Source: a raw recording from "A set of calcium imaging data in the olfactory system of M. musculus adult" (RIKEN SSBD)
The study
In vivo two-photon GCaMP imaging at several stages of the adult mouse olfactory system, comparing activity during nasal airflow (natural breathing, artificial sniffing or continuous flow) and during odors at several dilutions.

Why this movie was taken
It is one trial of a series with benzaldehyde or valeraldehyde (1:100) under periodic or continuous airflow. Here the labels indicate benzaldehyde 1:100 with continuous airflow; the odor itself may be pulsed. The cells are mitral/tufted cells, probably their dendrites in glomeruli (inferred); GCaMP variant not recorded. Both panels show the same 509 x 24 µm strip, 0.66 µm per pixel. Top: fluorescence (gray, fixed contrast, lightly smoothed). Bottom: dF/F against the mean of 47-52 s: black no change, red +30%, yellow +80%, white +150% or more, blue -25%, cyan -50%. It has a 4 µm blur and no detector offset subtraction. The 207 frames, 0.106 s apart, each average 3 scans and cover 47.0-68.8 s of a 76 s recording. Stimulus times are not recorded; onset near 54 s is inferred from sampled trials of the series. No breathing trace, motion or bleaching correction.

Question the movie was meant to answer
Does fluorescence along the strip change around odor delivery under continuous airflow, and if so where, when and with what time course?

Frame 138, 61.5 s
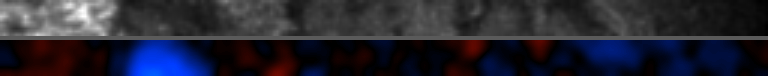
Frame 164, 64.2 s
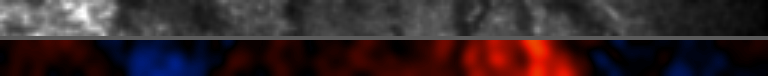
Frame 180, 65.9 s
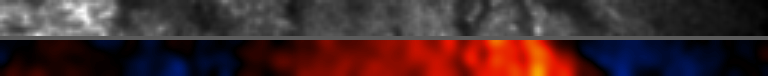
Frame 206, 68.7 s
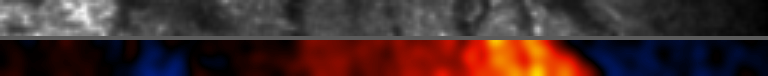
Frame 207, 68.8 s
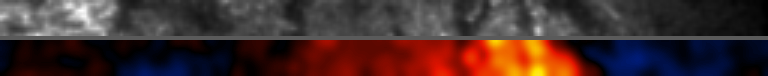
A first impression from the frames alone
A thin band stays active for seconds after the bursts end and leads the slow after-response. Seen: the band is the part of the pair that stays brightest between bursts. A small spot in it remains at 61.5 s, and from about 61.9 s it climbs ahead of the rest of the pair to about +70-80%, still raised at the end. In raw fluorescence it becomes a distinct bright line that was faint before odor. Inference: one or a few cells (a mitral/tufted apical dendrite or an external tufted cell) may hold a persistent, unpaced state, so the after-response would be cell-specific and not a whole-glomerulus sensory tail. Slow focus drift bringing a dendrite into plane is the main alternative.

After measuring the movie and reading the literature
Same bright spots rebound after odor ends
After a pulsed odor ends, the glow of one pair of odor-responsive units in a mouse's olfactory bulb falls sharply and then climbs again over several seconds, and the same few small spots brighten most in all four trials with continuous airflow, though why they do is not known.

Missing tests first. There is no z-stack, reference channel, blank trial, stimulus trace or sensory-input recording, and the test that would separate cell-specific rebound from indicator nonlinearity lacks brightness-matched frames (0-2 per continuous-airflow movie).

In this strip two adjacent glomerulus-like lobes flash at 1.66 Hz during benzaldehyde. The first reader saw a thin band between them that seemed to stay active and to lead a later brightening. The brightening is real: from +8% at 61.6 s the band climbs to +108% at 66-68.8 s, against +72% and +51% in the lobes. It resolves into small spots, with similar ones in and beside the left lobe.

Two parts of the description fail. The band does not generally stay active: its trough is below baseline in movies 29 and 30, near it in 25, and +22% in 26, where no full reset is shown. Nor does it lead: at normalised half-rise the band is first in 0 of 4 continuous-airflow trials. It is bigger, not earlier.

The spot pattern repeats in all 3 other continuous-airflow trials, with fine-map correlations 0.94, 0.85 and 0.91 against null maxima 0.44, 0.47 and 0.54; the periodic trial is marginal (0.56 against 0.43). Baselines return between files and lateral shift is at most 0.36 display pixel in these four movies, so slow focus drift is unlikely. Averaging three scans cannot make a seconds-long rise; the excerpt does hide how the continuous-airflow rebound ends.

Cell specificity is only partly supported. Eight spots were picked on movie 25. In the other three continuous trials the fraction of the odor signal seen again late exceeds the surround's in 17 of 24 comparisons, with almost no clipped pixels. Against it, late and odor fine maps correlate at 0.71-0.89, the main spot's excess over prediction is 24-26 counts for benzaldehyde but 3 for valeraldehyde, and one spot runs the other way in 3 of 4 trials. That the spots are mitral/tufted dendrites is inference. The claim covers one field, two odors and four trials.

Known work already has seconds-long OFF activity in mitral/tufted glomerular dendrites (PMC13066794) and occasional mitral off-responses (PMC4219419). What may be new is repeatable spatial detail inside a glomerulus pair. The source paper was not found, and two papers known by title could not be read. Residual odor, airflow change and circuit rebound all remain possible causes.

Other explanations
1) Glomerulus-wide after-response with better focus, more indicator, or GCaMP nonlinearity at the puncta: about 40%. For: late map resembles odor map (0.71-0.89). Display clipping is removed by a check, but indicator saturation is not; brightness-matched decay frames number only 0-2 per Con movie, so the deciding test could not be done.
2) Slow axial focus drift: about 5%. Time-locked to odor end in 4 of 4, two odors, dip before rise, baseline returns. No z-stack or reference channel, so odor-locked tissue displacement is not excluded.
3) Persistent unpaced firing carried through the offset: about 5%. The band falls below baseline in 29 and 30. Small residuals in 25 and 26 are the only support. During odor the band is paced at 1.66 Hz like the lobes, with shallower modulation (0.66 vs 0.77-0.80), partly clipping.
4) Residual odor, or a change of airflow after the odor, as the cause: about 30%. A longer benzaldehyde tail fits; a dip and slow rise fits less well unless inhibition masks the tail. No stimulus trace, no sensory-input recording.
(Items 1 and 4 concern different questions, space and cause, so these do not sum to one.)

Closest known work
Nearest, opened: PMC13066794, Thy1-GCaMP6f two-photon imaging of mitral/tufted dendrites pooled by glomerulus; OFF activity lasts seconds. Same: post-odor activity in these dendrites. Differs: ON and OFF anticorrelated across glomeruli; here a strongly excited pair rebounds with a pattern resembling its odor pattern. What is left as new: repeatable within-glomerulus spatial detail of a rebound.
PMC4219419 (opened): occasional mitral off-responses, none in almost 1000 external-tufted-odor pairs; cell bodies, not tufts of one glomerulus.
PMC5890244 (opened, a check, passages): diverse sister cells, first sniff only.
PMC8059884 (opened): some glutamate signals on MT dendrites decay slowly after offset. Its references name Matsumoto 2009 (odor-induced persistent discharge of mitral cells) and Patterson 2013 (odor afterimage), titles only; Patterson unavailable, Matsumoto not returned. Either may cover the core effect.
PMC3578271 (opened): juxtaglomerular OFF cells. PMC8127944 (opened): cites rebound after inhibition in tufted cells. PMC6597857 (opened): mitral excitation outlasting sensory input. PMC3610170 (opened): offset sniff bursts in awake mice give apparent responses. PMC4254087 (opened): long mitral bursts, not odor-locked.

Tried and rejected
Persistence through offset: rejected as the general account (below baseline in 29, 30); 25 and 26 keep small positive residuals. Lead: band first in 0 of 4 at normalised half-rise. Uniqueness of the band: rejected. Display clipping as sole cause of the punctum excess: rejected using clip-free odor troughs. Full reset in all trials (my earlier wording): rejected by movie 26. Lateral motion: too small. Late pacing under continuous flow: inconclusive (too few cycles); in movie 31, with pulsed airflow, the late band is paced at 1.68 Hz like the lobes. Movie 27: registration r 0.16, different field.
PROCESSING: times are averages of 3 scans (0.106 s) and cannot create a seconds-long rise. The 4 um blur is only in the dF/F panel; measurements used the gray panel. Its light smoothing and fixed 8-bit range blur puncta and clip 1.6-7.4% of band pixels in Con odor frames. Unsubtracted offset scales dF/F but not the absolute-dF ratios of a check. The 68.8 s excerpt end hides whether the Con rebound ends.

